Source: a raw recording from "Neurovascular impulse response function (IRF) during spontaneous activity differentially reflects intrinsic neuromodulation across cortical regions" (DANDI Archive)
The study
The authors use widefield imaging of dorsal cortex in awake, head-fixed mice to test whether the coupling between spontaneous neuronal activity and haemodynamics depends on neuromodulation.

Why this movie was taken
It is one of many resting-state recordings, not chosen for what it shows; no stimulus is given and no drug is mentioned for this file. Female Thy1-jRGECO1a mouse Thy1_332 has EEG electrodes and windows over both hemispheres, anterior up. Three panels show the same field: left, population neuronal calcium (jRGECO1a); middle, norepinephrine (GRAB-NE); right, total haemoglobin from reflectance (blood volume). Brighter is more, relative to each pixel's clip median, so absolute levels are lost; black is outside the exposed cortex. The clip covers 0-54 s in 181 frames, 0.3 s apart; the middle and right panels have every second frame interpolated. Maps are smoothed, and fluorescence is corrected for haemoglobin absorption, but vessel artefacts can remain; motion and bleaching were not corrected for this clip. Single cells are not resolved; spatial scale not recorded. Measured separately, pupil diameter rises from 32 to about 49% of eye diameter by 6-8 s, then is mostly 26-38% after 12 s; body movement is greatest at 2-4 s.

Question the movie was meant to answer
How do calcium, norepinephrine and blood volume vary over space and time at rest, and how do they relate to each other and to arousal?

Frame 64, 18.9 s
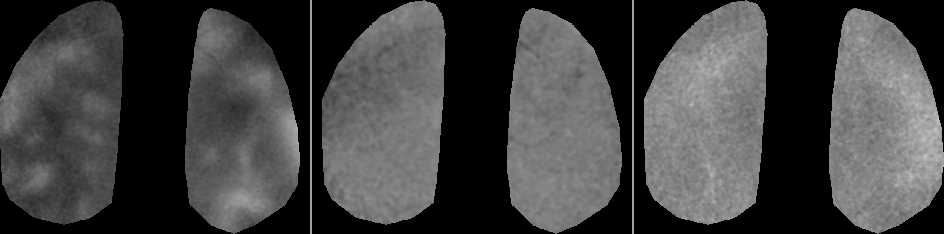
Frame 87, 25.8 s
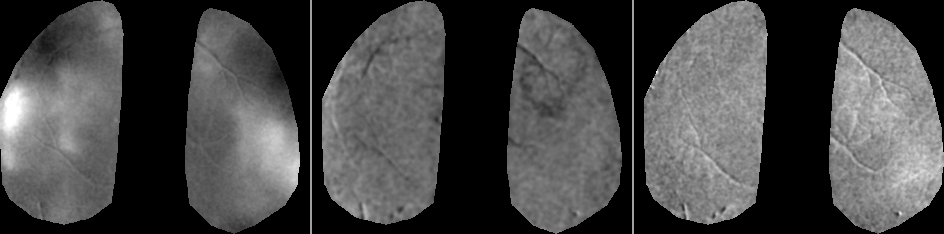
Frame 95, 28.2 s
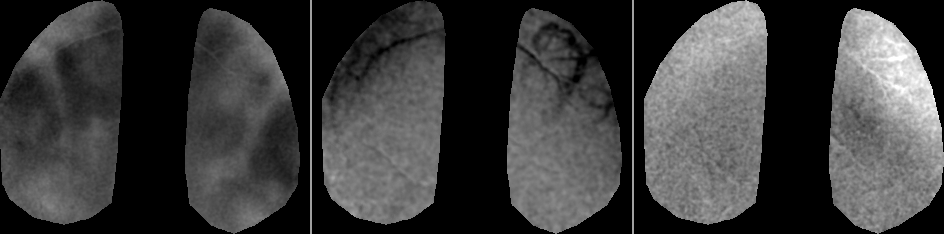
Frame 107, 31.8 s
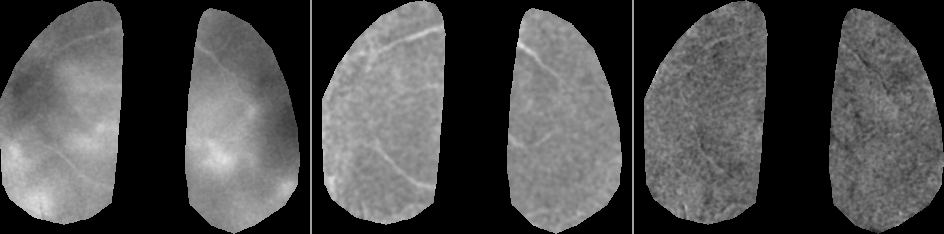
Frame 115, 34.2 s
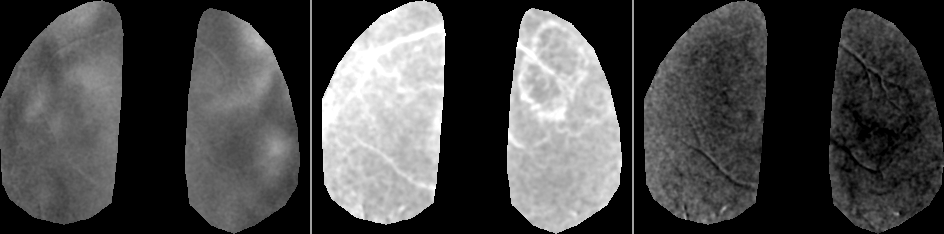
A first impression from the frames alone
A small anterolateral module switches as a unit between local hotspot and local silence. Seen: a compact site at nearly the same place is a local calcium peak at 13.8, 18.3, 24.6, 30.6, 32.4, 48.0, 52.8 and 54.0 s. Close to that spot, calcium is instead locally lowest at 15.3, 16.8, 36.0, 44.7 and 50.7 s. At 24.6 s it keeps firing while the neighbouring left medial cortex is deeply silent. A mirror site on the right is dark at 15.3 s and bright at 18.3 and 54.0 s. Established: mouse anterolateral frontal cortex contains premotor and orofacial motor areas with strong callosal and thalamic loops. Inference: this is one bistable node with its own up and down states, perhaps a licking or jaw premotor area, rather than part of a larger anterior wave. The notes treat these events as separate anterior patches.

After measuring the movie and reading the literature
A tiny paired frontal spot fires partly alone
In both recordings of one resting mouse, a small spot near the front-side of each half of the cortex repeatedly lights up, or stays out of the activity around it, usually together with its mirror spot, but it does not clearly flip between two fixed states.

What failed comes first. Two fixed states are not shown: the distribution is one right-skewed hump, bright bouts usually last a single 0.3-s frame, and only 1 of 4 unimodality tests in this mouse fell below 0.05. 'Silence' is relative: in the darkest tenth of frames the spot is at its 32nd-33rd percentile and its surround at the 57th-60th. It mostly fails to join the activity around it. Registration to an atlas and alignment with face video could not be done, so the licking or jaw idea is untested.

What is seen is a real local unit. Counting strong local peaks and troughs across the field without choosing a place, the two commonest sites of both are the same pair, left near (64,54) and right near (261,80). They are the 2 least predictable of 558 sites, though neighbours still explain 86-91% of their variance. The pair returns in the animal's only other recording opened. Blood volume follows locally by 0.6-0.9 s, and components standing for vessels and motion, taken away from the spots, predict none of their signal.

The mirror spots move together (r = 0.74). Twelve of 14 left bright bouts have a right partner, but only 11 of 22 right bouts have a left one. This coupling is ordinary: 59 of 278 left sites have a stronger partner, and bilateral resting activity is well known (PMC6510533).

Generality is weak. One of three other mice (850) has a clear focus with a blood-volume response; the foci in 798 and 839 lack one, all three were picked by eye of the map, and the exactly transferred position is unremarkable in all three.

Processing could shape but hardly create this. Smoothing and DoG filtering set a minimum spot size and add a surround of opposite sign, yet the unfiltered core-ring profile shows the same focus. Subtracting each pixel's median shifts where zero lies, so bright and dark labels are relative, but it cannot add variance at one place. Sampling calcium every 0.3 s may alias or clip faster events, so durations are uncertain. The 54-s excerpt is short.

The best reading is a small map area giving brief events of its own, perhaps orofacial. The nearest known result opened is the focal frontal tongue-jaw spot of PMC6859494, evoked under anaesthesia; orofacial cortex is also suppressed while other areas are active in a task (PMC8285666). What remains new is the spontaneous, mostly paired firing and opting-out of such a spot in one mouse. The source paper could not be opened.

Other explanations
1. Bistable node (first reader), about 7%. For: two Gaussians beat one by BIC in all four node traces, and Silverman's test is p = 0.025 in 1 of 4 (R in 891; 0.085 for L in 891). Against: one right-skewed hump; skewed unimodal fits do as well or better (main L 726.1 vs 735.0; R 705.1 vs 705.3); p = 0.105 and 0.50 in main while a synthetic bimodal control gave 0.00; median bright bout one frame.
2. Local gain or indicator patch, under 5%. Against: contrast barely follows the ring (r 0.15, 0.21), and the core can be low while the ring is above its median.
3. Vessel, haemoglobin-correction or motion artefact, about 3%. For: the left node lies by a vessel bend. Against: GRAB is not singular there in main (85th, 65th percentile), though 91st and 90th in 891. Five fine-scale components taken away from the nodes, a proxy for vessel and motion signals, predict none of the node signal (CV R2 -0.09, -0.04), and L-R r stays 0.76 after their removal.
4. Peak of a broad anterior wave, about 5% as a full account. For: core-ring r 0.80-0.82, neighbours explain 86-91%, some events are embedded in broad brightening. Against: largest residuals; the opposite node adds prediction (R2 0.906 to 0.922, 0.861 to 0.909).
5. Local NE release: unsupported; GRAB relation differs by side (L -0.3 at 1.2-1.8 s, R +0.46 at 0 s), SD only 0.2-0.3%.
6. Ordinary homotopic coupling explains the mirror part: likely, since 59 of 278 (main) and 50 of 265 (891) left sites are coupled more strongly.

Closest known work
Nearest opened: PMC6859494 (passages read): tongue-jaw stimulation evokes a focal frontal spot, tjM1, at 2.4 mm lateral and 1.8 mm anterior, and neurons there respond to small jaw movements. Same: compact anterolateral focus in widefield calcium imaging. Left as new: spontaneous bilateral events and non-participation at such a spot.
PMC8285666 (passages read): orofacial sensorimotor cortex is transiently suppressed while other areas activate. Same: an orofacial field can oppose its surround. Differs: trained, stimulus-locked.
PMC6510533 (passages read): ongoing widefield fluctuations are bilateral, strongest near the midline. Same: mirror coupling. Differs: area-level.
PMC7179949 (passages read): localised widefield components include mouth S1 and M2 modulated around licks. Differs: task, atlas-based.
PMC5328594 (passages read): spontaneous mesoscale motifs and homotopic maps, mouth S1 a named region. Differs: spike-triggered maps.
PMC6632233 (not in the open collection; title seen in a reference list): mirrored bilateral slow-wave activity within local circuits.

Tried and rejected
Bimodality: two states not supported; 1 of 4 Silverman tests below 0.05. Gain patch: rejected. Local NE driver: signs differ by side. Movement or pupil readout: not repeated. Absolute 'silence': rejected. Motion or vessel proxy with the nodes excluded: predicts nothing. Unusually strong mirror coupling: rejected. Fixed-position transfer to other mice: failed at the exact site. The mutant-sensor site test is dropped as uninformative. Could not be run: atlas registration, face-video alignment, 10 Hz calcium.

